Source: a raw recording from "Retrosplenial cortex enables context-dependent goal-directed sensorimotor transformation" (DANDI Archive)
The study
Thirsty head-fixed mice learn to lick for water within 1 s of a 3 ms deflection of one whisker, but only during one of two background noises, which alternate every 20 trials. Licking after a 10 ms tone is always rewarded. The authors ask how context changes the flow of cortical activity from sensation to movement.

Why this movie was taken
It is one of many recordings in the collection, not chosen for its content. Awake mouse PB189 is imaged through the cleared skull over the left dorsal cortex. jRGECO1a brightens with neuronal population calcium; single cells are not resolved. The mouse line is only inferred. One dF/F panel: anterior right, lateral up, midline along the bottom; the top right corner is outside the brain and may flicker. Pixels 27.8 µm. Pink noise plays (whisker rewarded). A whisker deflection comes at 2.9 s; no-stimulus trials are at 10.7, 21.6 and 29.7 s. No lick response is logged in any of these trials; other movements are unlisted. Each of 200 frames averages 15 raw frames (0.15 s), so fast sequences are blurred. Each pixel's 25th percentile is subtracted; grey runs from -2.9% to +9.7%. Blood volume, motion and bleaching are uncorrected.

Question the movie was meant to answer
Where and when does cortical brightness change, around the whisker deflection and at other times?

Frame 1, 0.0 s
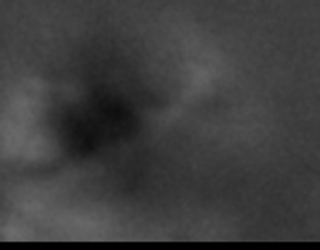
The dorsal cortex of an awake, thirsty mouse is a sheet of connected sensory, association and motor areas. A whisker deflection normally excites brainstem and thalamic neurons, which drive the contralateral barrel cortex; from there, activity can spread to secondary somatosensory and whisker motor cortex, and in trained mice to frontal areas that promote licking. jRGECO1a reports the pooled calcium of many neurons and their processes, not single spikes. Pink noise now tells the mouse that a whisker deflection is worth a lick, and the experiment will test how this context shapes the route from touch to movement. With no lick logged here, any whisker response should be relatively free of licking signals, though whisking or body movement could still contribute.

Before the stimulus, the cortex is fairly quiet but not uniform. A posterior-central territory, probably parietal and neighbouring somatosensory cortex, sits below its own 25th-percentile level, so its neurons are probably less active than usual. Posterior cortex, probably visual, the posterior midline strip, probably retrosplenial, and a small lateral patch further forward are modestly raised, while anterior cortex stays near baseline. This patchwork suggests ongoing, area-specific activity, although uncorrected blood volume could also darken or brighten regions.

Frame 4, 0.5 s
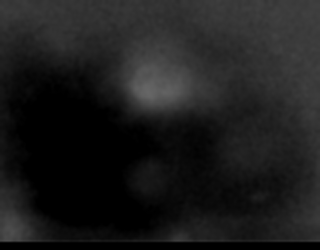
The cortex switches abruptly into a sharply divided state, more than two seconds before the whisker deflection, so this is ongoing activity rather than a response to touch. A diagonal band from lateral-central toward frontal cortex dips first, at about 0.3 s. In the next 0.15 s, posterior and medial cortex, probably including visual, parietal and retrosplenial areas, falls below the display floor from modestly raised levels. Over the same step, a lateral-central patch, probably somatosensory, rises out of the dipped band to roughly 2% above baseline, and a smaller medial island stays less suppressed than its surroundings.

Local excitation within a broad drop could reflect a spontaneous movement or a shift in arousal, with many neurons falling quiet together as jRGECO1a's calcium signal decays. Blood-volume changes usually develop more slowly, but brain motion could contribute to a drop this fast, and its true depth is hidden by the floor.

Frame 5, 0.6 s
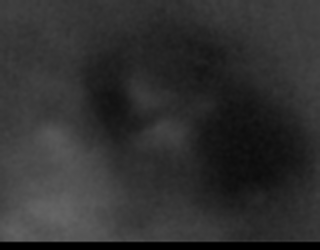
Posterior and medial cortex, probably visual and retrosplenial areas, rebounds almost at once: within 0.15 s it climbs from below the display floor to about 1% above baseline, while parietal cortex only regains baseline. Many neurons there probably resumed firing together, since synchronized spiking can raise jRGECO1a signal this fast. The lateral-central, probably somatosensory, patch falls from its rise to about 1% below baseline. Lateral-frontal cortex, probably orofacial and anterior motor areas, stays near -2%, but its medial neighbour starts to recover from an equally deep low. The balance has therefore flipped from lateral-central to posterior activity, without uniform recovery.

This is still spontaneous, as the whisker deflection is more than two seconds away. The alternation could reflect shifting arousal or an unlisted movement, or one cycle of a faster rhythm: in awake mice, visual and retrosplenial cortex share spontaneous bouts near 5 Hz (PMC12894671). Averaging would blur such cycles and hides whether activity travelled between areas. jRGECO1a loses half its signal in roughly 0.1-0.2 s in Thy1 mice and 0.4 s after viral expression (PMC6181368), so a drop this brief can be neuronal, although brain motion is not excluded.

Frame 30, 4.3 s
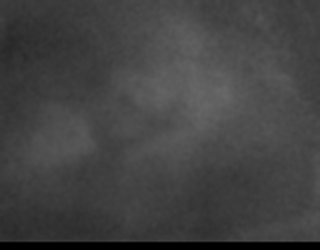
Posterior cortex keeps swinging before the whisker moves. Probable visual cortex drops to about -2% at 0.8 s and recovers in one step; a sharply bordered low then reaches the display floor by 1.7 s and turns into a rise of about 3-4% by 2.4 s. Many of its neurons probably quieten and then fire together. Because the low stops at what looks like an area border, whole-brain motion alone explains it poorly.

From 2.7 s, before the deflection, limb sensorimotor cortex rises alone; its forelimb part reaches about 3% at 2.9 s and fades by 3.3 s, so the mouse probably shifts a limb. As the whisker moves, a compact focus at the expected site of whisker barrel cortex climbs from under 1% to about 2% at 3.0 s, then disappears by 3.4 s. Its place and timing fit a touch response, though it edges up one step early and overlaps the limb activity. Secondary somatosensory and whisker motor cortex show no comparable focus. In a related task, later steps of the whisker sequence were weaker when mice failed to lick (PMC8285666).

From 3.8 to 4.3 s, probable tongue and jaw cortex rises diffusely to about 2%. Orofacial movement could drive it, although no lick is logged.

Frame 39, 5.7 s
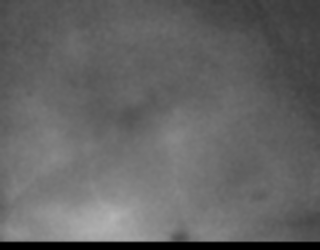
The dorsal cortex moves from patchy, area-by-area activity into a nearly global rise. Probable visual cortex first climbs to about 2% at 4.5 s inside a sharp border, shrinks to small foci by 5.1 s, then partly recovers. The diffuse orofacial and somatosensory rise also fades by 5.1 s, leaving a small central patch, probably barrel cortex, near baseline.

At 5.5 s probable tongue and jaw cortex rises again to about 2.5%, together with visual cortex at about 2%, while barrel cortex stays low. One step later, at 5.7 s, most of the cortex brightens together. The posterior midline, probably retrosplenial cortex, now leads in size at roughly 5%, much of medial cortex reaches 2-3%, and the barrel patch lags. Coming almost 3 s after the deflection, this is unlikely to be a direct touch response. An unlisted movement or a jump in arousal probably recruits many neurons at once, as in other awake mice, where movement drives widespread cortical activity; the early orofacial rise hints that face or jaw movement takes part. The speed favours calcium over slow blood-volume change, but small dark midline and frontal-medial spots, perhaps vessels, suggest that brain motion or blood contributes.

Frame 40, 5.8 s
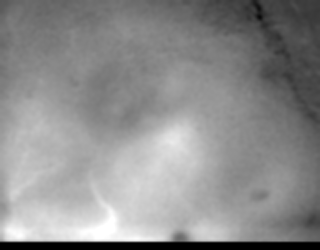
The cortex-wide rise surges within a single 0.15 s step, and limb sensorimotor cortex joins it strongly. A focus in central-medial cortex, probably forelimb and hindlimb somatosensory cortex with adjoining motor cortex, climbs from about 3-4% to 8%, with a broad band running medially at 6-7%. An oval lateral and posterior to it, probably barrel cortex, lags at roughly 3-4%.

This pattern suggests that the mouse starts a body or limb movement, whose motor commands and sensory feedback drive limb areas more than whisker areas, while arousal probably raises the rest.

The posterior midline, probably retrosplenial cortex, passes the display ceiling, but part of that is not neuronal: a curved, vessel-like branch brightens with it, and a dark line opens along the brain's frontolateral edge. Both point to brain motion or vascular change, so the true calcium rise is uncertain, especially near the midline.

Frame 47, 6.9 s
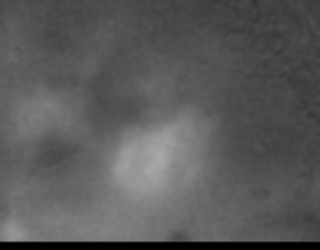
The cortex-wide surge gives way to prolonged activity in limb sensorimotor cortex. At 6.0 s this territory peaks near 9%, strongest in its anterolateral part, probably forelimb cortex, while most other areas are already fading. It falls to about 4% at 6.5 s, then its posteromedial part, probably hindlimb or trunk cortex, regains nearly 6% at 6.8 s, so renewed firing is likelier than calcium decay alone. Continuing body movement, with changing limb or postural feedback, could explain this shift, though none is logged.

While limb cortex pauses at 6.5 s, visual cortex climbs back to about 5% and a small patch in the anterior barrel oval reaches nearly 4%, perhaps with whisking. The rest of the oval stays comparatively low, which favours body feedback as the main drive. Visual cortex then shrinks; by 6.9 s its medial part drops to about 1-2%.

The posterior midline falls from the display ceiling within one step, along with the vessel-like branch, which strengthens the case for motion or vascular change there. The limb patch outlasts both, supporting a largely neuronal origin.

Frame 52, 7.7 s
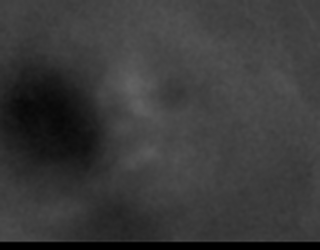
The cortex leaves its movement-like active state, and probable visual cortex goes on into a deep local low. Limb sensorimotor cortex holds about 5% until 7.0 s, then falls to about 2% by 7.4 s as most other areas settle near baseline, suggesting that body feedback and arousal drive subside together. Only weak foci of about 1.5% remain by 7.7 s, one in limb cortex and one near barrel cortex.

Visual cortex first refills its medial part at 7.0 s, reaching about 3%, but then slides through baseline at 7.4 s to about -2.4%. Its neurons probably quieten together, and jRGECO1a's decay would spread the fall over several steps. A smaller dip, probably retrosplenial, appears near the midline at 7.4 s, weakens, then returns further forward.

Delayed blood-volume increase after the surge could deepen the visual dip, but limb cortex was more active and does not undershoot. The resemblance to the 1.8 s low suggests that visual cortex repeatedly enters this quiet state.

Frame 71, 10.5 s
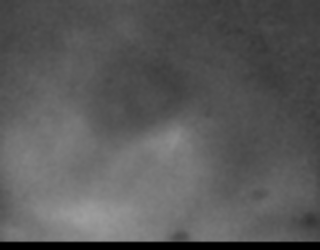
Cortex alternates rapidly between quiet and active patches, then makes two broad rises. Probable visual cortex jumps from its low to about 1% at 7.8 s and relapses one step later; its anteromedial part is still near -2.5% at 8.3 s, before most of the area holds about 3% from 9.0 to 9.3 s. Such quick, uneven reversals fit local networks quietening and firing together, and they weaken my delayed blood-volume explanation for the dip.

At 9.5 s visual cortex loses its rise in one step while barrel, limb, orofacial and frontal-medial cortex drop together to about -2 to -3%, so most of the cortex quietens at once. Probable retrosplenial cortex leads the recovery, at 3% by 9.6 s. By 9.8 s it reaches 4.5% and limb cortex about 3%, while visual cortex stays near baseline. Arousal or a brief movement could drive this rise.

After near-uniformity at 10.1 s a second rise starts, and by 10.5 s retrosplenial cortex is above 4%, limb and visual cortex near 3%, and the barrel oval lags near 1%. This repeats the 5.7 s pattern. It precedes the 10.7 s no-stimulus trial, so trial-related activity will need separating from it. Dark, probably vascular spots appear with both rises, so motion or blood may contribute.

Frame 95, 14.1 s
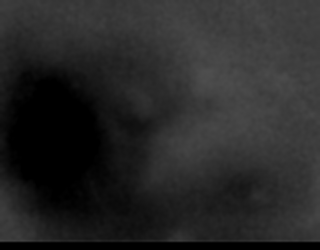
Cortex completes one movement-like rise, repeats it, then sinks into a deep posterior low. At 10.7 s, as a no-stimulus trial begins, probable visual cortex jumps to 5-6% and limb cortex to about 4%, while the barrel oval stays near 1%. The rise was already under way and nothing was delivered, so arousal or movement is likelier than a trial response. It collapses by 11.1 s, leaving a crescent near 3% in visual cortex. By 12.4 s limb and visual cortex again reach 4-5%, and a compact focus near 3% returns at the whisker barrel site active after the deflection, now without touch. Dark, probably vascular spots sharpen again.

At 12.9 s the balance reverses: the anterior barrel oval reaches about 4% as limb cortex fades to 2%. Self-generated whisking or local spontaneous firing could drive both barrel foci.

Posterior visual cortex dips from 13.2 s. At 14.1 s visual cortex falls below the display floor in one step, and retrosplenial, barrel, hindlimb and frontal-medial cortex drop to about -1.5%; forelimb and orofacial cortex stay near baseline. Joint quietening of visual neurons with part of the surrounding cortex probably explains this, since delayed blood-volume increase would be slower.

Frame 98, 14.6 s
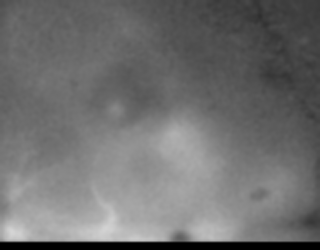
The cortex switches from shifting local lows into another broad, movement-like rise. Probable visual cortex rebounds from the floor to near baseline at 14.3 s, drops again to about -2.5% at 14.4 s, then reaches about 2-3% at 14.6 s. These reversals may undersample a rhythm of a few hertz, as in the spontaneous 5 Hz bouts described in awake mouse visual and retrosplenial cortex (PMC12894671).

Posteromedial limb or neighbouring parietal cortex dips at 14.3 s, when the anterior barrel oval rises to about 1%. By 14.4 s the oval has dipped, while probable forelimb cortex rebounds from about -1% to 2%, one step before the global surge lifts it to nearly 6%. Motor commands or limb feedback may therefore begin before widespread arousal drive. The oval again lags, except for one small focus near 4% at the whisker barrel site that brightened after the deflection, perhaps with self-generated whisking.

Probable retrosplenial cortex reaches about 7%, but the vessel-like branch and frontolateral dark line return, so motion or vascular change contaminates that value.

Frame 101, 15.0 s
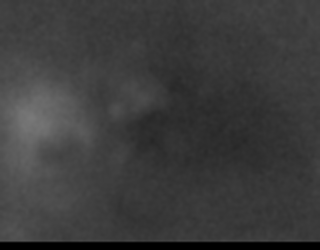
The cortex drops out of its movement-like state within about 0.4 s, much sooner than after the 5.8 s surge. Probable forelimb cortex falls from nearly 6% to about 3%, then 1.5%, and ends slightly below baseline. With no sustained limb activity, the trigger was probably a brief twitch or postural adjustment, and most of its neurons probably fell quiet together.

Visual cortex breaks from this decline: its lateral part climbs to nearly 4% at 14.7 s while other areas fall, and still holds about 3% at 15.0 s around a medial notch near baseline. A global artefact would not rise locally against the trend, so its neurons probably keep firing.

The barrel oval dips below baseline at 14.8 s, then regains up to about 1% as limb cortex sinks, a small reversal resembling that at 12.9 s.

The retrosplenial peak falls by more than half in one step with the vessel-like branch, so motion or vascular change probably inflated it. The wider fall needs no such artefact, because jRGECO1a can lose half its signal in 0.1-0.2 s in Thy1 mice (PMC6181368), although the indicator line here is only inferred.

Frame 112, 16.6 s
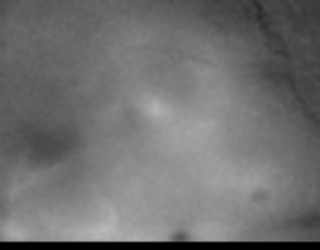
The cortex falls quiet almost as a whole, then enters another broad, movement-like rise with no trial event. Probable visual cortex first fills its medial notch, reaching 2-3% at 15.3 s, while anterior barrel cortex dips. One step later, at 15.5 s, visual, retrosplenial, barrel, hindlimb and frontal-medial cortex fall together to about -2.5% or the display floor, with orofacial and forelimb cortex less affected. They largely rebound at 15.6 s; visual and barrel cortex drop to about -2.5% again at 15.8 s, partly recover, and visual cortex nears the floor at 16.2 s. Lows that reverse this fast suggest an undersampled rhythm of a few hertz, such as the 5 Hz bouts shared by visual and retrosplenial cortex in awake mice (PMC12894671), and not slow blood-volume change.

At 16.5 s orofacial, retrosplenial and limb cortex all reach about 1-2%, so no single body map clearly leads. By 16.6 s most areas reach 3-5% and retrosplenial cortex nearly 6%, with a 6% focus at the barrel oval's anterior border. Visual cortex climbs too, yet its low persists as a notch near 1%, so a shared drive, probably arousal, seems to add to local activity. The frontolateral line and dark midline spots return, so motion or blood may supply part of it.

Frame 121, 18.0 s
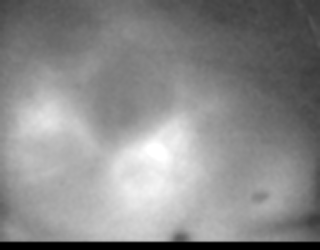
Limb sensorimotor cortex dominates two movement-like surges and stays active between them, so the mouse is probably making one longer bout of body movement with no trial event. At 16.8 s probable forelimb and hindlimb foci reach about 8%, with a sharp edge against the lagging barrel oval, while visual cortex fills its notch. Most areas then fall towards baseline by 17.6 s, but limb cortex keeps 3-4%, which suggests continuing motor commands and limb feedback.

Visual cortex meanwhile builds locally to 3-4%. At 17.7 s forelimb cortex jumps from about 3.5% to nearly 7%, while visual cortex gains less than 1%, so limb drive leads the second surge. By 18.0 s limb cortex passes the display ceiling, lateral visual cortex reaches 8%, and the oval stays near 4%. Arousal probably amplifies areas already firing, which would explain the uneven gain.

The vessel-like branch brightens with the retrosplenial peak at 16.8 s, then darkens at 17.6 s, consistent with motion or blood change. It does not brighten clearly at 18.0 s, so the second surge looks more neuronal, though dark midline spots remain.

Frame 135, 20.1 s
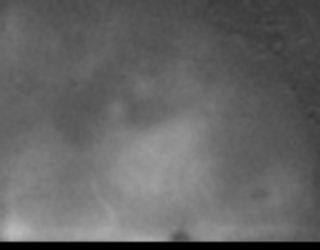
Limb sensorimotor cortex stays strongly active for almost 2 s, then drops sharply, so the mouse is probably finishing a sustained bout of body movement. Its focus shifts while the rest of the cortex fades: posteromedial limb cortex, probably hindlimb, leads at 19.1 s, forelimb cortex dips to 6% at 19.5 s, and by 19.8 s an enlarged focus includes forelimb cortex near the display ceiling. Changing limb commands and feedback fit better than lingering calcium. Limb cortex then falls by about half in 0.3 s, to about 4.5% by 20.1 s, as expected if firing largely stops.

Visual cortex joins a broad posterior rise at 18.8 s, keeps a focus near 7% at 19.1 s, then fades to about 2-3%. The barrel oval still lags, but the small focus recurs at the whisker barrel site, perhaps with self-generated whisking.

Retrosplenial signal saturates by 18.3 s as the vessel-like branch brightens, so the second surge is not as free of contamination as I suggested. The midline dims at 19.1 s and saturates again with a brighter branch at 19.2 s, a speed that favours motion over slow blood volume.

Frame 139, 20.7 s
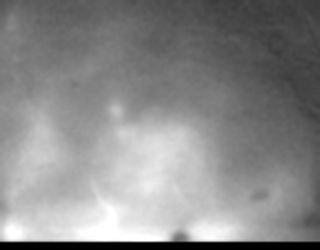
Limb sensorimotor cortex re-accelerates instead of falling quiet, so the mouse probably paused only briefly within a longer bout of body movement; my note at 20.1 s called its end too early. Limb cortex climbs from about 4.5% to 8% over roughly 0.6 s, keeping a sharp border with the barrel oval. This stepwise build-up suggests repeated motor commands and limb feedback adding to calcium not yet cleared.

Lateral visual cortex rises alongside and jumps to about 6% by 20.6 s, one step before limb cortex peaks, while frontolateral cortex gains little. Arousal therefore probably acts unevenly, or visual neurons have their own movement-related drive. The small focus intensifies to 6-7% at the same whisker barrel site that brightened after the deflection. It stands out most here, so local barrel activity during self-generated whisking is plausible, though unusually strong indicator expression could also mark it.

Retrosplenial cortex holds 5-6% until 20.3 s, then climbs to the display ceiling by 20.7 s as the vessel-like branch brightens, so motion or blood again inflates the midline. The no-stimulus trial at 21.6 s may start from this active state.

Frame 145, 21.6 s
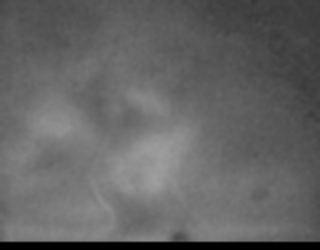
Limb sensorimotor cortex outlasts the rest of the surge, then falls quickly as the body-movement bout probably winds down. By 21.0 s probable retrosplenial cortex has dropped from the display ceiling to about 7.5%, along with the vessel-like branch, but limb cortex peaks near 9% and becomes a compact, sharp-edged territory. The midline falls to about 6% at 21.1 s and returns only partly, with the branch, at 21.3 s, while limb cortex keeps about 8%. Its persistence suggests continuing limb drive as the midline artefact and wider arousal subside. It then falls to about 4.5% at 21.6 s. Probable visual cortex broadens to about 6% at 21.0-21.1 s, then shrinks to a lateral focus near 4%.

The barrel oval behaves separately. Its recurring focus weakens by 21.1 s and returns at 21.3 s; a neighbouring focus joins at 21.5 s and becomes an anteriorly extended streak near 4% as the first fades. Strong indicator expression alone would not produce this changing position, so local barrel activity, perhaps from self-generated whisking, is likelier. It starts before the no-stimulus trial.

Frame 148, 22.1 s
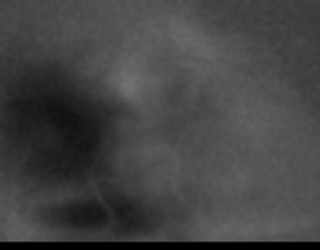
Cortex leaves the movement-like state and probable visual cortex enters another low, as limb drive ends. The decline began before the 21.6 s no-stimulus trial, and no distinct response marks it. Limb cortex falls from 4.5% to about 2.4% at 21.8 s and then settles near 1%.

The visual low starts in the medial notch, while lateral visual cortex still holds about 2%. By 21.9 s it fills most of the area, and by 22.1 s its deepest part, about -2%, lies further anterolaterally. Quietening may therefore spread across a local network, at a speed compatible with jRGECO1a decay in Thy1 mice (PMC6181368). Delayed blood-volume increase could deepen the low, but limb cortex again does not undershoot.

Probable retrosplenial cortex dips at 21.8 s, recovers slightly, then drops to about -1.5%, so it does not simply follow visual cortex. The anterior barrel streak fades, leaving a focus near 2% at the oval's posterolateral edge by 22.1 s, perhaps from whisking or local firing.

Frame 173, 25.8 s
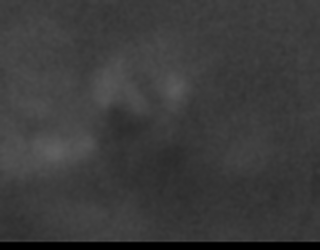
The cortex stays out of the movement-like state, and probable visual cortex alternates between quiet and active. Its low reaches the display floor at 22.5 s and gives way to an arc of 2-3% by 23.4-23.6 s. At 23.7 s visual cortex collapses to the floor in one step, with retrosplenial cortex falling to about -2%, and rebounds to about 1% one step later; a shallower dip follows at 24.0 s before patches of 2-3% from 24.3 to 25.1 s. Local networks probably quieten and fire together, and such quick reversals may undersample a faster rhythm. The later lows follow no surge, which further weakens delayed blood volume as their cause.

Probable orofacial cortex acts differently: it climbs to nearly 3% at 23.9 s, through the visual collapse, then sinks to about -1.4% at 25.2 s. Barrel cortex fires its own brief focus near 3% at 24.5 s, without touch. Self-generated face or whisker movement, or spontaneous firing, could explain both. Retrosplenial cortex weakly opposes visual cortex at 23.4 and 25.2 s but joins the 23.7 s fall, so the two are not consistently opposed.

Frontal cortex slowly loses about 1-2%, perhaps as arousal or blood volume settles. By 25.8 s two weak foci appear around the oval, again without a trial event.

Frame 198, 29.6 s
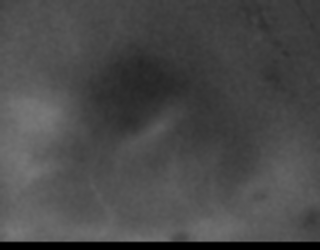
The cortex continues its patchy resting alternation, passes one deep visual low and a small broad rise, then probably enters a weak movement-like state just before the 29.7 s no-stimulus trial. Probable visual cortex holds a focus near 2% at 26.4 s and weaker foci until 27.0 s, when retrosplenial cortex sinks to about -2%. The midline then recovers as visual cortex collapses to the display floor at 27.3 s, so its low precedes the visual one by about 0.3 s. Cortex anterior to the barrel oval, probably orofacial, reverses from about -1.5% at 26.7 s to above 2% at 27.2 s while visual cortex falls. Areas therefore quieten and fire on separate schedules, which a shared blood-volume or motion signal would not easily produce.

At 28.1 s the midline reaches about 3% in a small broad rise, and limb cortex peaks near 3% one step later before both fall by 28.4 s. A brief limb adjustment is likely. Visual foci return near 2% by 28.8 s.

By 29.6 s visual and midline cortex rise to 2-3% and frontal-medial cortex to about 1%, while the oval sinks to about -1%. A narrow streak along its border with limb cortex may be early limb drive. The faint vessel-like branch, frontolateral line and dark midline spots return, so motion or blood may contribute.

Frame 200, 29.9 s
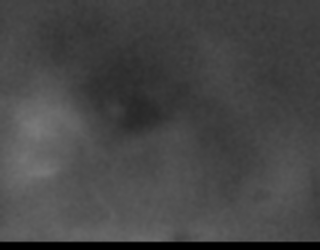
The cortex makes a brief broad rise and falls back within about 0.3 s, so the mouse probably undergoes a small arousal change or a twitch, without sustained body movement. At 29.7 s probable visual and retrosplenial cortex reach about 4%, and a band anterior to the barrel oval, perhaps orofacial or motor, climbs to about 1.5%. By 29.9 s most areas return towards 1% or below. The rise began before the no-stimulus trial, and no distinct response marks it.

Limb cortex gains little and the streak beside it disappears, so my suggestion of early limb drive now looks weak. Because the frontolateral line and midline spots fade with this fast fall, motion may supply much of the shared change.

Visual cortex still holds about 3%, however, while the medial oval sinks to about -1% beside a faint persistent focus. These local differences outlast the shared change and fit separate activity in each area.

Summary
In this dorsal cortex, local activity alternates with broader states that probably reflect arousal and body movement. Probable visual cortex repeatedly falls quiet, with deep lows at 0.5, 1.7, 7.7, 14.1, 15.5-16.2, 22.5, 23.7 and 27.3 s. Several last only one or two steps, and some (0.5, 15.5, 23.7 s) take retrosplenial cortex with them. Such quick reversals suggest joint quietening, perhaps an undersampled rhythm of a few hertz; visual and retrosplenial cortex share spontaneous 5 Hz bouts in awake mice (PMC12894671).

Broad rises interrupt this at about 5.7, 9.8, 10.5, 12.3, 14.6 and 16.6 s, the last opening activity that lasts until about 21.5 s; weak rises follow at 28.1 and 29.7 s. In the strongest, limb sensorimotor cortex reaches 8% or more and often outlasts the rest, while most of probable barrel cortex lags. Motor commands and limb feedback probably drive limb cortex while arousal raises wider areas unevenly. No movement record confirms this. The midline peak is less trustworthy: a vessel-like branch brightens with it, and in a calcium-insensitive control mouse the midline also rises to about 6%. That control lacks the local barrel flickers and the deep visual-site lows seen here.

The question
The movie answers this in part. A compact focus at the whisker barrel site rises to about 2% at 3.0 s, just after the 2.9 s deflection, and is gone by 3.4 s. The same site brightens after no-lick deflections in another recording of this mouse and in a second mouse, but not in the calcium-insensitive control, so a touch response is likely. It is not proven by one trial: forelimb cortex was already rising from 2.7 s, and the focus also recurs without touch. No comparable focus appears in secondary somatosensory or whisker motor cortex. The orofacial rise at 3.8-4.3 s and the 5.7 s surge are too late to be direct responses.

Elsewhere, visual cortex swings locally, while limb and midline cortex dominate the surges. At the 10.7 s no-stimulus trial visual cortex reaches 5-6%, but the rise began earlier and nothing was delivered; the trials at 21.6 and 29.7 s fall during ongoing changes. One deflection without a lick, 0.15 s averaging and only pink noise cannot establish a touch-to-movement sequence or a context effect.

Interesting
1. Visual and retrosplenial cortex sometimes fall together for a single step (0.5, 15.5 and 23.7 s), but at 27.0 s the midline dips about 0.3 s before visual cortex. They may share bouts of a fast rhythm without a fixed order. Confidence is moderate for the shared lows, low for the rhythm. Full-rate imaging with pupil video and blood-volume correction could test it.

2. Limb cortex outlasts the surges at 5.8 and 20.7 s, and forelimb cortex rises one step before those at 14.6 and 17.8 s; at 5.5 s orofacial and visual cortex rise first, and at 16.5 s no area clearly leads. Movement of different body parts may start different surges. Confidence is moderate for the persistence, low for the lead. Aligning full-rate imaging to limb and face video, then silencing limb cortex, could test it.

3. The focus that follows the deflection recurs at the same site without touch (12.4, 14.6, 18.9, 20.7 and 21.3 s), and another appears beside it at 21.5 s. It could be one or a few whisker columns active during self-generated whisking. Confidence is moderate for local barrel activity, low for its cause, since uneven indicator expression could contribute. Mapping single whiskers, filming whisking and imaging a calcium-independent signal would distinguish these.

